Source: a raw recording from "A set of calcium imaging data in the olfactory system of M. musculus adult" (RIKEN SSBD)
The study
Two-photon GCaMP imaging of sensory neurons, their terminals in olfactory bulb glomeruli, and mitral/tufted (M/T) cells, comparing activity during nasal airflow and during odors at several dilutions.

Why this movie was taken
One trial of a concentration series (Hex 1:300, 1:900, 1:2700, 1:8100 and a blank), made to compare responses across dilutions. This is Hex (hexanoic acid or hexanal) 1:300, the strongest Hex listed; odor and dilution are inferred from the file label. Living tracheotomized adult mouse, GCaMP3 in M/T cells (dendrites in glomeruli, inferred), artificial sniffing, one cycle per 0.6 s (inferred). Both panels show the same 509 x 24 µm strip, 0.66 µm per pixel. Top: gray fluorescence. Bottom: dF/F against the mean of 48-53 s; black no change, red +30%, yellow +80%, white +150% or more, blue -25%, cyan -50%. 207 frames, 0.106 s apart, each the mean of 3 scans, from 48.0 to 69.8 s of a 73 s recording. Odor times were not recorded; onset near 55 s is only inferred from sampled trials of the series, and offset is unknown. No motion or bleaching correction; shifts or drift can mimic changes. Glomerular borders are not labelled.

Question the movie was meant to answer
Does M/T fluorescence change around the inferred odor time, where along the strip, in which direction, and is there any sniff-linked rhythm?

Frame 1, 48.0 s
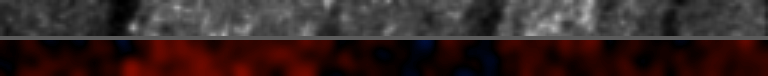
Mitral and tufted cells, the bulb's output neurons, each send a primary dendrite into one glomerulus, where axons of sensory neurons sharing a single receptor excite it. External tufted cells can amplify this drive, while periglomerular and other interneurons restrain it, so the same odor can raise activity in one glomerulus and lower it in another. GCaMP3 reports calcium entering during depolarization and spiking, with a lag of a few tenths of a second that would blunt a 0.6 s sniff rhythm. Sensory neurons can also respond to airflow itself (PMC7378796), so artificial sniffing may drive this circuit even without odor. The strong Hex dose should test what odor adds.

About seven seconds before the inferred onset, the dendrites are probably in this resting, airflow-driven state. Their labelled neuropil forms textured patches separated by dim gaps, probably glomerular borders or blood vessels. One broad patch, roughly 130 µm across, sits modestly above its own baseline, by about 10%. The brightest patch and the patch at the far end are also slightly raised, by about 5%, and the dendrites flanking the broad patch are within about 3% of zero. That rise could be spontaneous or sniff-driven calcium, but slow drift or focus shift could also produce it; one frame cannot reveal a rhythm.

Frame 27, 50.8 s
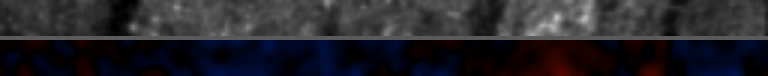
Before the inferred odor time, M/T dendrites follow a regular rhythm that matches the artificial sniff: calcium in every patch rises and falls once per 0.6 s, with no lasting gain. In the broad patch, peaks at about 48.6, 49.2, 49.8 and 50.4 s stand 6-8% above baseline and the troughs between them about 5% below. Flanking dendrites swing by only a few percent. This rapid, repeated reversal makes the slow drift suggested earlier an unlikely cause of the 48.0 s rise.

The brightest glomerular patch swings most, about 10% either side of baseline, and has earlier timing. It peaks near 48.45, 49.1, 49.7 and 50.3 s, about 0.1 s ahead of the broad patch each time, and is already rising again now while the broad patch is still slightly low. In other work, sensory axons and M/T cells lock to the sniff with a spread of peak times, and tufted and mitral cells prefer different phases (PMC7378796). Receptor input, local inhibition or cell-type mix could therefore explain the offset. Shared motion or focus shifts would not easily give one patch a consistent lead.

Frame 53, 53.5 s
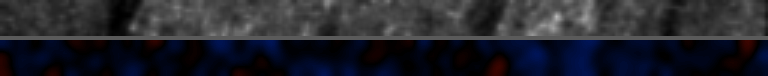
Still before the inferred odor time, M/T dendrites keep cycling with airflow, with no lasting gain or loss of calcium. The broad patch peaks near 50.9, 51.6, 52.2, 52.8 and 53.4 s, one peak per 0.6 s sniff, swinging roughly from 7% below to 7% above baseline. The brightest patch swings by about 10% either way and its dimmer neighbour by slightly less, while the gap beside them barely follows, so most of the rhythm comes from labelled neuropil rather than from a strip-wide brightness change.

The timing offset repeats in every cycle. At 51.7 s the brightest patch has already fallen below baseline while the broad patch is only returning to it; at 52.55 s the brightest patch has begun its next rise while the broad patch is still low. The brightest patch therefore leads by about 0.1 s, and flanking dendrites fall in between. This strengthens the case for glomerulus-specific timing, probably set by receptor input and local inhibition. At 53.5 s both are at or slightly below baseline, falling from a sniff peak, with no odor response evident.

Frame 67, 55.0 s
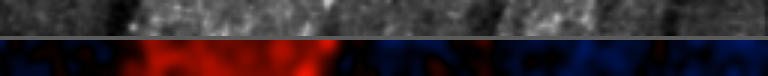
M/T dendrites of the broad patch now probably receive the first odor-driven excitation. Their calcium jumps from about 5% below baseline at 54.9 s to roughly 17% above it at 55.0 s, higher than any of the patch's earlier airflow peaks, which stayed under 10%, and matching the inferred onset. The rise fills about 130 µm of neuropil and stops at the dim gap on one side and at a sharp border on the other, beyond which dendrites stay near baseline. Such confinement, with unchanged texture, argues against motion. It fits sister dendrites excited together by sensory axons sharing a Hex-sensitive receptor, perhaps amplified by external tufted cells, although this width could hold two adjacent glomeruli.

Dendrites in the brightest patch still follow airflow up to this moment: about 10% low at 54.2 s, 10% up with neighbouring neuropil at 54.5 s, low again at 54.9 s. They are only starting their next upswing now, at about 3% below baseline, and show neither an odor gain nor clear inhibition yet. Whether the broad patch's rise outlasts one sniff remains open.

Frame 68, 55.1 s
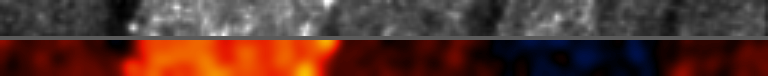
M/T dendrites in the broad patch are now being driven hard: their calcium climbs from about 17% to roughly 45% above baseline in a single 0.1 s step, well beyond any earlier airflow swing. Because GCaMP3 lags, so steep a climb probably means that sensory input is still depolarizing these cells and they are firing in a burst, rather than responding to one brief input. The whole patch rises together within the same borders, with somewhat higher spots near the edge away from the dim gap. This supports shared glomerular drive, but does not settle whether one or two glomeruli are involved.

Dendrites on either side now stand 8-10% above baseline, about twice their highest airflow peak, so they too are probably receiving weak odor input in this first sniff, although out-of-focus light from the active patch could add to it. The far patch, about 8% up, is still within its airflow range. The brightest patch stays about 2% below baseline at the moment when each earlier sniff carried it 6-10% above. Its airflow upswing is failing on the first odor sniff, the first hint of suppression or lost drive.

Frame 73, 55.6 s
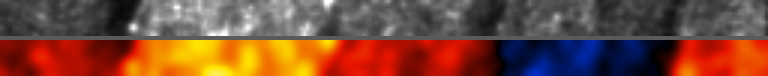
The odor drive now outlasts one sniff and arrives in sniff-timed pulses. Calcium in the broad patch's M/T dendrites peaks near 60% above baseline at 55.2-55.3 s, sags below 50% by 55.4 s, then climbs past its first peak to about 65% at 55.6 s and is still rising. This second upswing follows the first by about 0.6 s and starts before GCaMP3 has recovered, so responses add.

Dendrites on either side, and the far patch beyond the brightest one, also answer the first sniff, reaching about 15% at 55.2 s, above their airflow range. They fall back and then jump at 55.6 s, to 20-25% in the flanks and 35% in the far patch. These glomeruli probably have weaker or slower Hex input that builds over sniffs. The far patch's gain is hard to ascribe to stray light from the broad patch, because the dendrites between them do not brighten.

Those intervening dendrites miss the shared rise and slip to about 10% below baseline in the brightest patch and 5% in its dimmer neighbour. That is no deeper than their airflow troughs; what has gone is the upswing. Interneuron inhibition recruited by active glomeruli or a loss of sensory drive could cause this.

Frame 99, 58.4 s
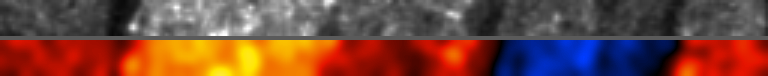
M/T dendrites in the broad patch now hold a sustained odor response with a clear sniff rhythm on top. Calcium peaks once per 0.6 s, near 55.8, 56.4, 57.0, 57.6 and 58.2 s, at roughly 80-90% above baseline, and falls to about 50-60% between peaks. The peaks build over the first three sniffs and then change little, so drive is steady with weak adaptation so far. Flanking dendrites cycle between about 15% and 35%, and the far patch between about 25% and 60%, each peaking slightly before the broad patch.

The dendrites between them, in the patch that was brightest before odor and its dimmer neighbour, stay about 10-16% and 5-9% below baseline. Their airflow swing has nearly vanished, from about 9% either way to about 2% in the brightest patch, which sits at or just under its former trough level. In a blank trial of the same series this patch sinks only about 6% and keeps cycling, so the lost rhythm is odor-linked. Lateral inhibition could cancel the airflow activity, but in other work suppressed M/T calcium nearly always came with reduced glutamate input (PMC8059884), so lost excitatory drive is at least as likely. Opposite-signed neighbours argue against strip-wide drift.

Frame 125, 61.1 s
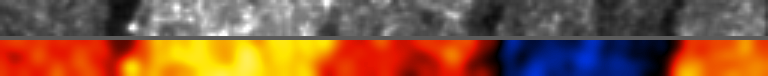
M/T dendrites still hold the odor response about 6 s after it began, pulse by pulse, suggesting that Hex is still present and that adaptation is weak. Calcium in the broad patch peaks every 0.6 s, from about 78% above baseline at 58.8 s to about 76% now, with troughs near 45-50%.

Flanking dendrites and the far patch are not scaled copies of the broad patch: they turn earlier in each sniff. At 59.75 s the broad patch is still at its low while they are already rising, to about 30% and 42%; at 60.7 s it holds about 70% while they have already fallen to near 20%. Their peaks and troughs lead by somewhat under 0.1 s. This makes stray light an unlikely main cause of the flanking response and suggests separate glomeruli driven at different sniff phases, probably through differences in receptor input and inhibition.

The dendrites between them stay about 10-16% below baseline in the brightest patch and 3-9% in its neighbour, varying by only a few percent. Their airflow rhythm therefore remains flattened through every sniff, consistent with lasting inhibition or lost excitatory drive.

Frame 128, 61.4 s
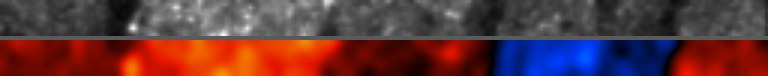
M/T dendrites across the active glomeruli lose calcium together over about 0.3 s, half a sniff cycle, probably because sensory drive pauses between sniffs and GCaMP3 decays. The broad patch's calcium falls from roughly 75% to about 40% above baseline, mostly after 61.2 s. Flanking dendrites drop from about 33% to 12-16%, and the far patch loses nearly two thirds of its gain. The flanks and far patch fall further by 61.2 s, when the broad patch has barely changed, as in earlier sniffs. Their troughs match those of earlier sniffs, but the broad patch ends below its earlier ones, so the odor may be ending. In a blank trial of this series activity shifts back at about 61.2 s, which fits delivery stopping now; only a missing next rise in the broad patch would show it.

The suppressed dendrites deepen from about 12% to 20% below baseline in the patch brightest before odor, lower than at any earlier moment, while its neighbour barely changes. A sniff-linked fall is therefore returning there, from airflow input or pulsed inhibition, although a focus change could contribute.

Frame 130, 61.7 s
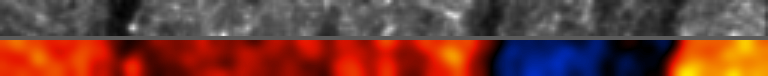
M/T dendrites of the broad patch now appear to lose their odor drive while their neighbours still receive the next pulse. Calcium in the broad patch falls from about 40% to 17-20% above baseline in 0.2-0.3 s, its lowest since the response began, when the next rise was due, one sniff after its 61.15 s peak. The fall at 61.4 s was therefore probably the start of this longer loss, not just a pause between sniffs.

Flanking dendrites climb instead, from about 12-16% to 30-38%, and the far patch roughly triples its gain to nearly 60%. Opposite changes across a sharp border argue against motion or focus drift. These pulses arrive on the usual 0.6 s schedule. The flanks reach their usual height and the far patch is somewhat higher than on its last few sniffs, so they look mainly like one more sniff response rather than a rebound. As Hex ends, the remaining odor may still drive these glomeruli but not the broad patch, which peaks later in the sniff; inhibition of the broad patch, or release of its neighbours, is also possible.

The suppressed dendrites recover to about 12% below baseline, and their dimmer neighbour nearly to zero, so an airflow-like upswing is returning, though lasting release is not yet shown.

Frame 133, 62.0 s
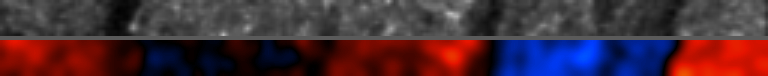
M/T dendrites of the broad patch have now probably lost their odor drive. Their calcium sinks step by step from about 15-20% above baseline to near zero, with spots slightly below, and the upswing expected after the 61.15 s peak never appears. This smooth fall resembles GCaMP3 decay after firing stops or becomes sparse.

Flanking dendrites and the far patch behave differently. They hold near their peak until about 61.8 s, then drop to roughly 15% and 28%, close to or above their levels one sniff earlier. Their 61.7 s rise was therefore a sniff-timed pulse, not a lasting rebound, whether from remaining odor or airflow.

The dendrites between them sink again, to just under 20% below baseline in the patch brightest before odor, the same trough as at 61.4 s one sniff earlier, and its neighbour sinks with it. Their sniff swing is thus reappearing, but around a lowered level. Suppression that persists as the broad patch quiets makes that patch unlikely to be its only source. Slow interneuron inhibition, inhibition from other active glomeruli or reduced sensory drive could sustain it.

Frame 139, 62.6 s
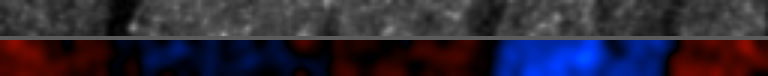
M/T dendrites now go through one full sniff cycle while the odor response fades. Calcium in the flanking dendrites and far patch dips at 62.0-62.1 s, peaks at about 62.25 s, roughly 0.6 s after the 61.7 s peak, and falls again by 62.6 s. The far patch reaches only about 38%, down from nearly 60% one sniff earlier, and ends near 10%, and the flanks also peak lower, so their drive is probably weakening, as if Hex were clearing.

The broad patch's dendrites swing only about 10% in all, from about 5% below baseline to about 5% above it and back, which resembles their pre-odor airflow response. They are still low at 62.2 s, when the flanks have already risen, and peak near 62.4 s. This lag of about 0.1 s supports their later sniff phase and makes shared motion a poor sole explanation.

The patch brightest before odor rises to about 11% below baseline, then returns to about 20% below; its dimmer neighbour follows with a smaller swing. They follow airflow again, but from a lowered level, so inhibition or reduced input is outlasting the broad patch's response.

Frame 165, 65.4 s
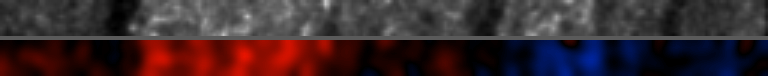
M/T dendrites are returning to airflow-driven cycling, but not all glomeruli recover alike. In the broad patch, calcium peaks on every sniff, and each peak is higher than the last: about 6% above baseline at 63.0 s, 11% at 63.6 s, 15% at 64.2 s, 16% at 64.75 s and nearly 20% now, with troughs rising from about 6% below baseline to just under it. These pulses stop at the patch's old borders and now reach twice its pre-odor airflow peaks, so the patch's response to plain airflow may be enhanced by raised excitability or residual odor.

The flanking dendrites decay steadily, from about 15% at the 62.8 s peak to small airflow swings of a few percent. The far patch loses its gain by about 63.2 s and then cycles mostly slightly below baseline, so its odor drive has probably ended.

Suppression is easing incompletely. The patch brightest before odor regains much of its airflow swing: its peaks climb from about 8% to 3-4% below baseline and its troughs from 18% to 14% below. Its dimmer neighbour touches baseline at its peaks. Inhibition or reduced input therefore probably lingers, although slow drift could contribute.

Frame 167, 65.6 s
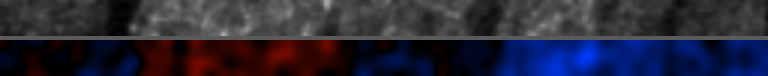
M/T dendrites across the strip lose calcium together over about 0.2 s, as airflow drive drops between sniffs and GCaMP3 decays. The broad patch's dendrites fall from nearly 20% to about 7% above baseline, so their 65.4 s rise was another brief sniff pulse rather than a sustained rebound. Flanking dendrites slip from slightly raised to near or just below baseline. They have mostly fallen by 65.5 s, when the broad patch still holds about 14%, which fits its later sniff phase.

The patch brightest before odor sinks from about 7% to 15% below baseline, and the neuropil beyond it, including the far patch, also dips, to about 8-11% below. The similar drop almost everywhere could include shared motion or focus change, but that would not explain why the broad patch stays raised while the brightest patch stays low. Lingering inhibition or reduced input probably still holds the latter down, with the airflow swing on top, though slow drift could contribute to its low level.

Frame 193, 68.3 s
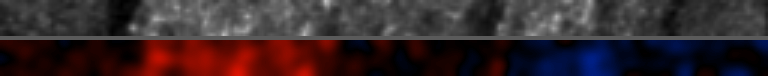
M/T dendrites have settled back into airflow-driven cycling, with no new odor response. In the broad patch, calcium peaks on every sniff, near 66.0, 66.55, 67.2, 67.8 and 68.3 s, at about 15% above baseline, and falls back to about zero in between. The peaks have stopped growing but remain above the pre-odor ones, so altered excitability, residual odor or drift may still add to the airflow response.

At 66.9 s the broad patch is at its low while flanking dendrites are slightly raised, again supporting its later sniff phase and arguing against shared motion alone.

The patch brightest before odor cycles between about 3% and 15% below baseline, peaking about 0.1 s before the broad patch in each sniff. Its rhythm is thus back, at somewhat over half its pre-odor size, but its mean level, about 9% below baseline, has stopped recovering. Lingering inhibition, reduced input and drift remain unresolved.

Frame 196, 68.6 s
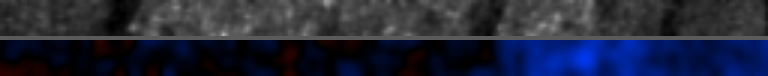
M/T dendrites run through the falling half of another airflow cycle, as sensory drive drops and GCaMP3 decays. The broad patch's dendrites hold about 12-16% above baseline until 68.4 s, then fall through roughly 5% to near zero by 68.6 s. Flanking dendrites, only slightly raised at 68.3 s, have reached baseline by 68.4 s, again supporting the broad patch's later sniff phase. Its return to baseline means that its recent high readings were pulse peaks; slow drift should have lifted the troughs too.

The patch brightest before odor sinks from about 5% to 14% below baseline, its dimmer neighbour to about 13% and the far patch to about 8% below. All the neuropil beyond the dim gap is now low, although Hex had excited the far patch. Besides lingering inhibition or reduced input, a regional focus change or drift could therefore contribute to the low levels there.

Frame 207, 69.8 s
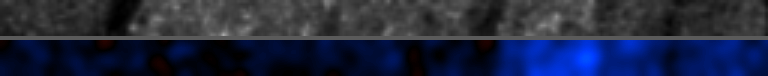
M/T dendrites complete two airflow cycles with no sign of renewed odor drive. The patch brightest before odor rises to about 5% below baseline at 68.8 s and again at 69.4 s, one 0.6 s sniff apart. The broad patch's dendrites peak after it each time, at about 69.0 and 69.6 s: they are still about 7% up at 69.1 s while the brightest patch has already fallen, and still at baseline at 69.4 s when it has risen. The brightest patch therefore leads by a little over 0.1 s, as in earlier cycles, probably through earlier sensory input, different local inhibition or a different mix of mitral and tufted cells; shared motion would not produce this lag.

The broad patch's peaks have shrunk from about 15% to 8-11% above baseline, close to their pre-odor size, so its enhanced airflow response is probably fading. By 69.8 s both patches have fallen, the broad patch to slightly below baseline and the brightest patch to nearly 20% below. The brightest patch still cycles around a lowered level. Lingering inhibition, reduced input and regional drift remain possible explanations.

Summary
Mitral and tufted (M/T) cell dendrites collect sensory input within single glomeruli, while local interneurons can restrain them, so one odor can push neighbouring glomeruli in opposite directions. From 48.0 to 54.9 s, M/T calcium cycled every 0.6 s with airflow, by about 5% either way in one broad patch and 9% in the brightest patch, with no lasting gain. At 55.0 s calcium jumped in the broad patch, about 130 µm wide, reached about 45% above baseline at 55.1 s and 60% at 55.2 s, then pulsed with each sniff between about 45-60% and 70-90% until 61.1 s, showing little adaptation. Flanking dendrites and a far patch joined weakly on the same first sniff (about 15% at 55.2 s) and more strongly from 55.6 s. The dendrites between them lost their airflow upswings from 55.1 s: the brightest patch stayed about 13% below baseline with its rhythm almost flattened. From 61.4 to 62.0 s the broad patch lost its gain, probably as Hex ended, while flanks and far patch gave one more full pulse at 61.7 s. Airflow cycling then resumed, with temporarily enlarged pulses in the broad patch and a lowered, smaller rhythm in the brightest patch to 69.8 s.

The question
Largely answered. M/T fluorescence changes at the inferred odor time: it rises in the broad patch (55.0-55.1 s), its flanks and the far patch (55.1-55.6 s), and falls in the dendrites between them. Sharp borders, opposite signs and tissue shifts under about 0.4 µm argue against motion. A sniff-linked rhythm is clear: a 0.6 s cycle runs in every patch before, during and after odor, nearly flat only in the suppressed dendrites during odor. Without a sniff record its lock to airflow is inferred from that period. A blank trial shows only small steps at about 55.2 and 61.2 s, which fits a roughly 6 s delivery and shows that switching the odor line alone lowers the brightest patch by about 6%, with its rhythm intact. Single trials at the three weaker doses repeat every direction. The broad patch's mean gain falls from about 65% to 46% with dilution and the flanks' from about 26% to 8%. One trial per dose, run in order, cannot separate dose from trial order.

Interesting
1. Suppression removes the airflow rhythm, outlasts excitation, and does not track it. The brightest patch's swing shrinks from about 9% to 2% during odor and recovers to 6%, at a mean still 9% low; the blank ends only about 4% low. It is deeper at weaker doses (about 24% at 1:8100) although the excited glomeruli are weaker, which is hard to explain by lateral inhibition from them alone. Reduced sensory drive is an alternative: in other work suppressed M/T calcium nearly always came with reduced glutamate input (PMC8059884). Trial order, the patch's lower resting brightness in this trial and stray light could also contribute. Test: image sensory terminals and glutamate in the same glomeruli, block GABA receptors, and randomize doses.

2. Odor responses end at different times. At 61.7 s the broad patch collapses while its flanks reach 30-38% and the far patch nearly 60%, a pattern repeated at all doses. Different receptor sensitivity as odor clears, or release from inhibition, could explain this. The divergence is clear, its cause a guess. Test: repeat with a measured odor trace and silence the broad patch's input.

3. Glomeruli keep different sniff phases. The brightest patch leads the broad patch by about 0.1 s in nearly every cycle before and after odor, and flanks and far patch also lead it during odor. Input timing, inhibition or the mix of mitral and tufted cells (PMC7378796) could set this. Confidence is high for the order, low for the cause. Test: record airflow, image faster and vary sniff rate.

4. The broad patch's airflow pulses grow after odor, to about twice their pre-odor height at 65.4 s, then shrink. The two strongest doses show a larger swing than before odor; the two weaker doses and the blank do not. Residual odor or raised excitability could explain it. Test: repeat strong doses with a faster odor purge.

